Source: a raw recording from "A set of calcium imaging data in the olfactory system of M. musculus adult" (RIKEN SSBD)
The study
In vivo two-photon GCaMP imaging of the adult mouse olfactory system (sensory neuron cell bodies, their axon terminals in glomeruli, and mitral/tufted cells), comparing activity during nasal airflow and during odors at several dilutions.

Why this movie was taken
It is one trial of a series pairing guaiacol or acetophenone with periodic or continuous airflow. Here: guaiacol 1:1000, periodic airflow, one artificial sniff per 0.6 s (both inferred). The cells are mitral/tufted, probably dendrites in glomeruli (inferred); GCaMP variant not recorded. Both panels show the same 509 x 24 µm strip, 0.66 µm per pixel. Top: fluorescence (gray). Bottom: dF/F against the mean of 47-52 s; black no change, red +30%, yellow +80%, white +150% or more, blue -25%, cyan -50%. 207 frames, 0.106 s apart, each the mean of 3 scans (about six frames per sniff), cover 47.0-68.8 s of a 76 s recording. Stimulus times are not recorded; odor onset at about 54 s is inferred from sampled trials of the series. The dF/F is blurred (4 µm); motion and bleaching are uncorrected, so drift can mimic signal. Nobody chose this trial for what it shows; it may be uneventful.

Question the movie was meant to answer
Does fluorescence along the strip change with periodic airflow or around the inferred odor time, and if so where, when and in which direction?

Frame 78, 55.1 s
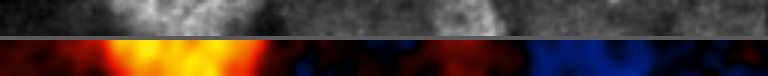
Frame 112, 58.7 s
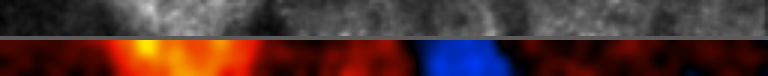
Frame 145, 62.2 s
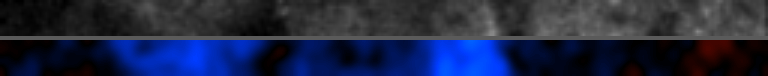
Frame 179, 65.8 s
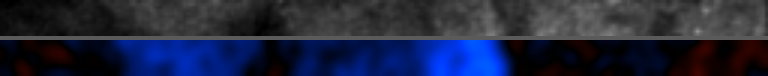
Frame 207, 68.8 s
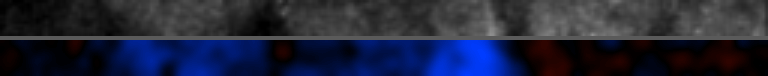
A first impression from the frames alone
The strongest responder loses most of its airflow rhythm after odor while its neighbor keeps cycling. After its last burst near 60.1 s the left territory falls below its pre-odor mean with almost no ripple at 62.2 s. It recovers only a partial swing by 68.8 s. The middle territory keeps a swing of about pre-odor size, so airflow was still arriving. Odor and mechanical responses are known to share the sensory cAMP cascade, so guaiacol may have desensitized airflow sensing in one receptor channel only. Lasting inhibition or tuft hyperpolarization would look the same.

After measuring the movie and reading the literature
Strong odor response leaves airflow rhythm weakened
In both guaiacol trials with pulsed air, the most strongly excited patch of the mouse olfactory bulb lost about three quarters of its rhythmic response to plain air pulses and regained only about half within eight seconds, while the patch beside it kept its full rhythm; why is untested.

Mitral and tufted cells follow each puff of air through the nose even without odor, and part of that rhythm is attributed to touch-like sensing in olfactory neurons (cited). What remains of it after a strong odor?

Seen: in 2 of 2 guaiacol trials the left glomerulus (L) is tripled in mean by odor. Its swing to plain air then drops to roughly a quarter and returns only to 0.45 and 0.53 of normal by the end. The middle glomerulus (M), in the same frames, is at 1.03 and 1.09, so air was still arriving. A measure that assumes no waveform agrees. Motion, saturation, repeated frames and spill-over do not explain it, and three-scan averaging acts equally before and after.

The first reader overstated two points. The rhythm is reduced, not gone. And L is not alone: R1, excited mainly at onset, ends at 0.67 and 0.71. "One receptor channel only" is wrong.

The acetophenone trials help. L, not excited by that odor, keeps its rhythm in 2 of 2. R2, the most sustained responder there, ends at 0.08 and 0.16, though its loss builds slowly. Over both odors, 8 of 12 excited patch-trials lost rhythm and 0 of 8 unexcited ones did, but these are only ten patch-odor pairs from probably one mouse, sorted by cut-offs chosen afterwards.

Untested: the cause. Sensory terminals were not imaged. Sensory adaptation remains my first choice at about 45%: peaks are lost more than the floor, recovery is slow, and published habituation of such signals is mainly peripheral. Several measurements speak against a simple version. Guaiacol-excited M is spared in 2 of 2. L peaks fall only about a tenth during odor. Loss tracks excitation poorly. M is silenced by acetophenone and then rebounds to 3.3 times its normal swing. Lasting inhibition or hyperpolarization (about 37%) fits those facts at least as well, although L's suppression by acetophenone clears within about two seconds. A delay of the remaining L ripple is real but not specific, because other patches also shift.

The nearest paper opened, PMC4585128, shows odor weakening later odor responses. What may be new is odor weakening the response to plain air within seconds, next to a spared neighbor. The probable source paper could not be opened and may already plot this. I rate it a new case of a known kind, with an unproven mechanism. Imaging sensory terminals in the same glomerulus would decide.

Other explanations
1. Lasting bulbar inhibition or after-hyperpolarization of the tufts, about 37%. For: suppression without excitation exists here (acetophenone: L falls to about 54% of mean); acetophenone M is silenced, then rebounds out of phase; R1 loses swing while guaiacol is still on. Against: L's acetophenone suppression clears to about 90% of swing within 2 s, far faster than after guaiacol; Moran et al. find little M/T suppression without loss of input. Receptor antagonism could also give suppression without excitation.

2. Lingering odor, as tonic activation or antagonism, about 10%. For: clearance from mucus can be slow. Against: L mean is below baseline and falls fast after the last pulse.

3. Indicator non-linearity or slow calcium clearance, about 5%. Against: the mean is below baseline. Indicator kinetics were not measured.

4. Motion, focus, bleaching or stopped airflow, under 3%. Against: checks, with M intact in the same frames.

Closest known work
Nearest opened: PMC4585128 (excerpts). A 30 s odor lowers later odor responses in M/T GCaMP2 glomeruli for minutes while nerve stimulation still works, so the site is peripheral. Same: glomerular loss after odor. Left as new here: the test stimulus is plain airflow, within the first 8 s, after about 6 s of odor, with a spared neighbor in the same scan.

PMC8059884 (excerpts): M/T suppression mostly matches reduced glutamate; adaptation grows with dose. Airflow rhythm after odor not described in the passages read.
PMC6597857 (excerpts): artificial inhalation; clean-air responses taken late after odor; no loss described there.
PMC13116878 (excerpts): airflow-driven basal activity differs between glomeruli; no seconds-scale aftermath in the passages read.
PMC7378796 (excerpts): sniff-locking; no aftermath in the passages read.
PMC4672005 (excerpts): M/T adaptation over odor sniffs.
PMC4299258 (Connelly 2015) and PMC3761593 (Patterson 2013): not in the open collection; either may be closer.

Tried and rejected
Motion (at most 0.07 px), repeated frames (0); saturation (0.06%); spill-over; uniform dimming (M unchanged).

Could processing have made it? Each frame averages 3 scans; calculated attenuation at the sniff frequency is about 5%, identical before and after odor. Waveform harmonics are small in both periods, and the shape-free swing agrees with the fit. The 4 um blur and dF/F baseline affect only the color panel, which I did not use for swing. The excerpt ends at 68.8 of 76 s, so full recovery is not seen. The strip shows one narrow slice of each glomerulus.

Dropped: a timing delay specific to L, because R2 and R3 also shift; a graded link between excitation and later loss; phase without a reference, because of frequency error; brightness across movies, because contrast appears scaled per file. All ten searches used, with no direct report found.

